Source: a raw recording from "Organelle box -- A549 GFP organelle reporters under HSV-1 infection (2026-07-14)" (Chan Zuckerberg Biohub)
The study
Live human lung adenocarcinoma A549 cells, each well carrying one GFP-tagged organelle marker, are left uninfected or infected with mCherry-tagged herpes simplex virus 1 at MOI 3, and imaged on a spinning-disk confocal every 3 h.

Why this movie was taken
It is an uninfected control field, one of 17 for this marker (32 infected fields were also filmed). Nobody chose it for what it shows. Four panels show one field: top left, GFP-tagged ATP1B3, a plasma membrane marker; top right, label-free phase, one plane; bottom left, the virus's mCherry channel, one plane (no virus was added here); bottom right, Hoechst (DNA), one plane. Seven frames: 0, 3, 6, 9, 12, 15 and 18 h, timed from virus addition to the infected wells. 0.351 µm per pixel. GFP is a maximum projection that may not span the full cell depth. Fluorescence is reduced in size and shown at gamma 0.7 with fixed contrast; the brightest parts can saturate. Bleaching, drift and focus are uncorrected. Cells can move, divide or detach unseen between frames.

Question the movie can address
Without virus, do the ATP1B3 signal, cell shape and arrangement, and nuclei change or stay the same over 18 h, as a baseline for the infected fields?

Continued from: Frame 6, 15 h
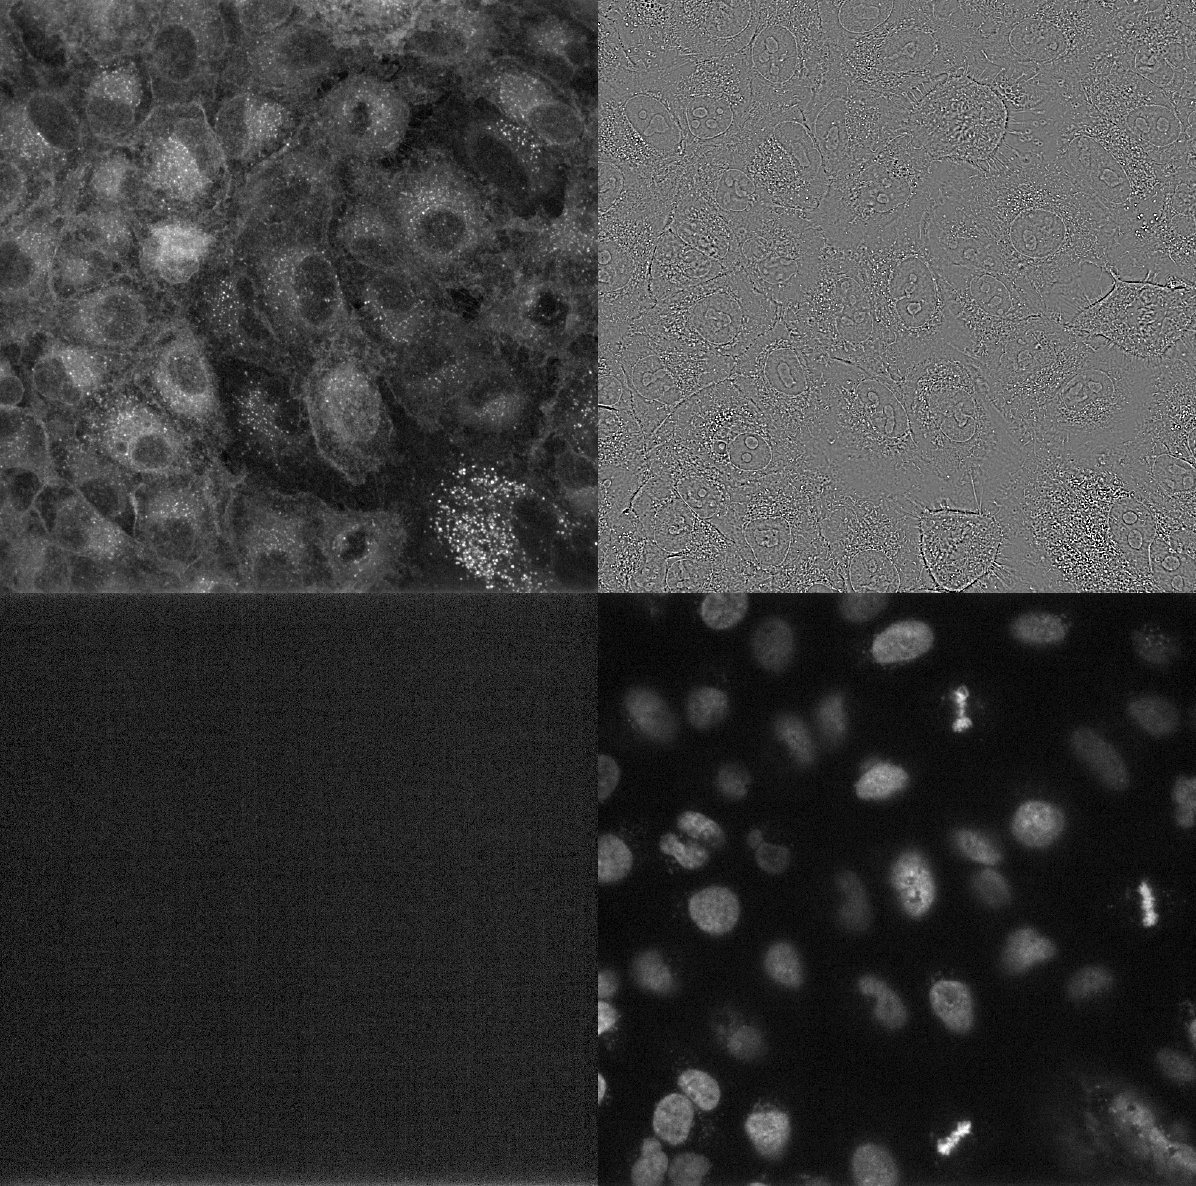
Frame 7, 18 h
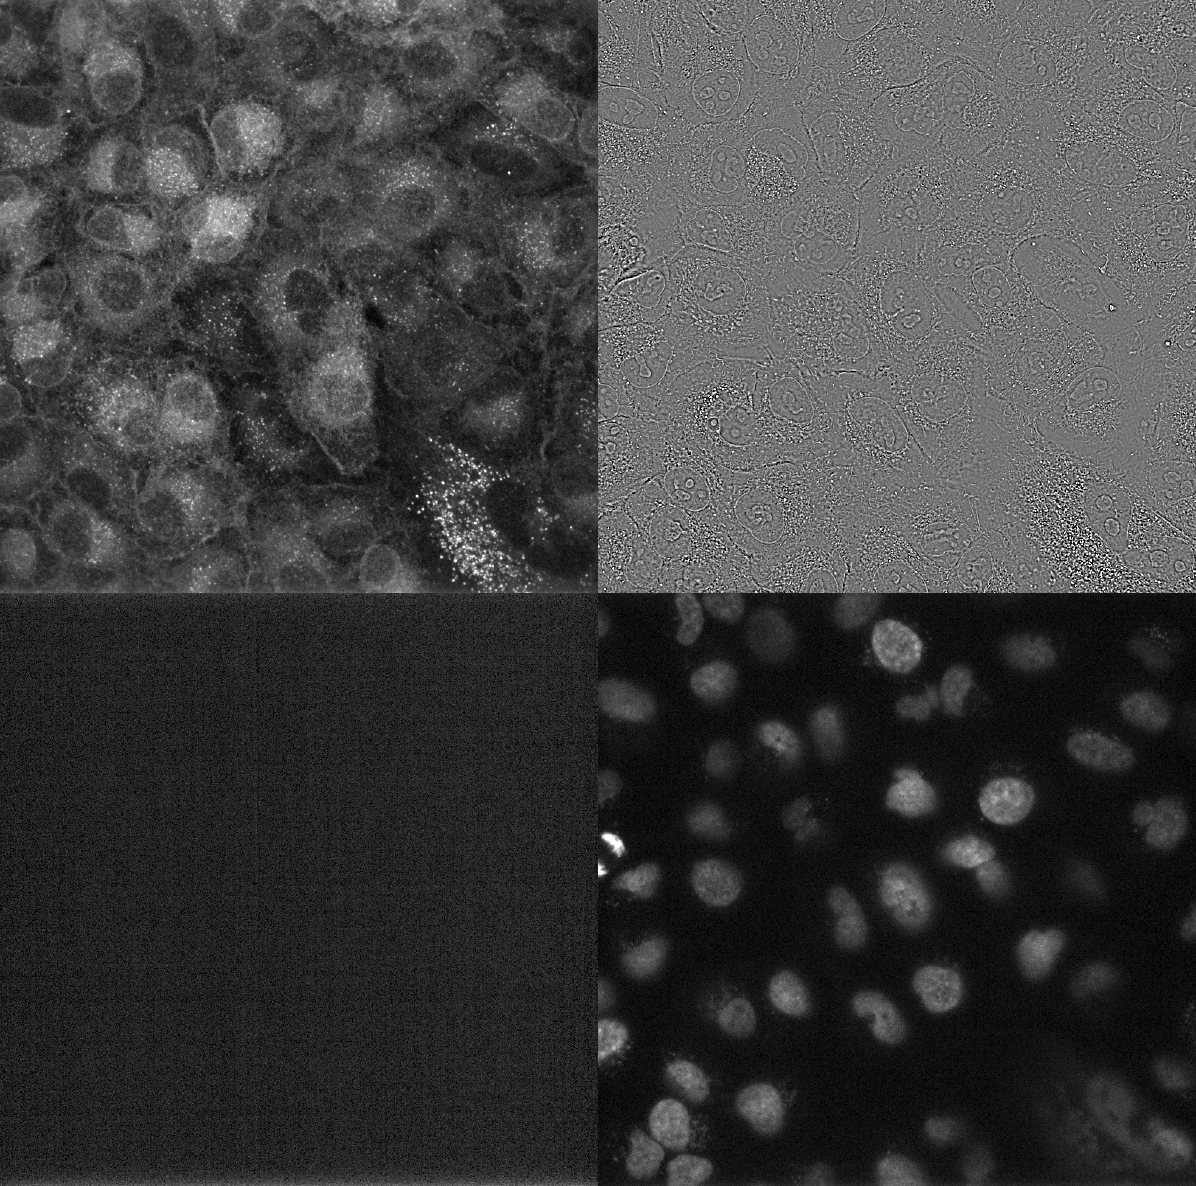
The mitotic cells from 15 h have left mitosis and respread, with no rounded outlines left at their sites and the slits beside them closed, although one narrow slit now shows near the centre. The lower cell is replaced by two small, dim nuclei, as expected of reforming daughters. The upper is replaced by two irregular nuclei with a small body between them, so the abnormal nucleus probably divided and passed on its irregularity; a lagging chromosome could explain the extra body. The right-hand cell's daughters cannot be identified confidently. At the left edge, two bright crescents in a contracted cell replace a round nucleus, best read as anaphase or telophase, though the edge cuts the cell off.

The left-of-centre nucleus looks irregular and fragmented again. Its compact cell remains intact and still carries the brightest ATP1B3 cap in the field, which favours lobulation and focus over death but leaves stress possible.

ATP1B3 keeps faint borders, no weaker than at 15 h or 9 h, with brighter perinuclear caps in several left-hand cells, probably secretory or endosomal pools. mCherry stays at background. Over 18 h, uninfected cells therefore closed gaps, divided and weakened their border signal, mostly before 9 h, changes that cannot by themselves be attributed to virus.

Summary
A549 cells spread, adhere and divide while maintaining a surface pool of Na⁺/K⁺-ATPase, tagged here on its β3 subunit. At 0 h they formed a gapped sheet, with ATP1B3 along borders, edge protrusions and puncta. Spreading and migration probably drove closure: bare space fell from about 24% to 14%, 7% and 1% of the field at 3, 6 and 9 h, and was gone by 12 h. Several distinctive cells stay recognisable near their places from 0 to 6 h, so a large field shift is unlikely, though cells may have entered. Paired nuclei suggested division by 12 h. Three cells were in mitosis at 15 h, with narrow slits beside two of them; their sites held respread cells at 18 h, when an edge cell was in probable anaphase or telophase. Visible nuclear profiles rose by roughly half over 18 h. Strong ATP1B3 borders weakened by about 45% between 3 and 9 h, then held steady. Total field signal stayed within about 10% of its starting level, so net bleaching is an unlikely cause; the marker spread over more cell area fits better. Bright one-sided perinuclear caps grew in some cells after 9 h. Internalisation, new synthesis and focus remain possible contributors.

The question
Largely answered for this field: the baseline is not static. Cell arrangement clearly changed from an open patchwork (0 h) to a closed sheet (6, 9 and 12 h). Rounding, condensed chromatin and small local gaps occur without virus (15 and 18 h), while lobed or fragmented-looking nuclei are present from 0 h. Most nuclei otherwise stay oval and intact, and no cell death was clearly seen. Border ATP1B3 fades early, but average perinuclear signal relative to the rest of the cell did not rise, so a general shift from surface to interior is not shown; bright caps are a feature of individual cells. mCherry stayed at background throughout. Two other uninfected fields, one from this well and one from another, also closed their gaps and lost border strength. One infected field did the opposite: cells lost cover and rounded as mCherry rose, and ATP1B3 signal fell to about a fifth. Border fading alone is therefore not a sign of infection, whereas loss of cover and total signal may be. Sampling every 3 h cannot give typical rates; the remaining control fields are needed.

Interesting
1. A cell with a multilobed nucleus (3–12 h, possibly from 0 h) probably entered mitosis at 15 h, with an uneven plate, and left two irregular nuclei and a small body at 18 h. Nuclear abnormality may be inherited, or cytokinesis may have failed. Moderate confidence; film every few minutes with labelled histone and membrane.

2. The large corner cell has dim ATP1B3 apart from dense puncta, granular phase texture in the same area, and fine Hoechst-channel grains (clearest 6–15 h). It could be senescent or lysosome-rich. The puncta may be tagged pump or autofluorescence; they have no mCherry counterpart and do not match the Hoechst grains point by point, which weakens broad-spectrum autofluorescence without excluding it. Test with untagged cells, LAMP1, GFP antibody and senescence-associated β-galactosidase.

3. Several cells on the crowded left side hold bright one-sided ATP1B3 caps by 18 h. The brightest belongs to a cell that became compact by 12 h as its bean-shaped nucleus (6–9 h) turned faint and irregular. Thickening could simply project more signal, or a Golgi or recycling-endosome pool could expand; stress in that cell is also possible. Low to moderate confidence; compare densities using full z-stacks, organelle markers, surface biotinylation and a viability dye.

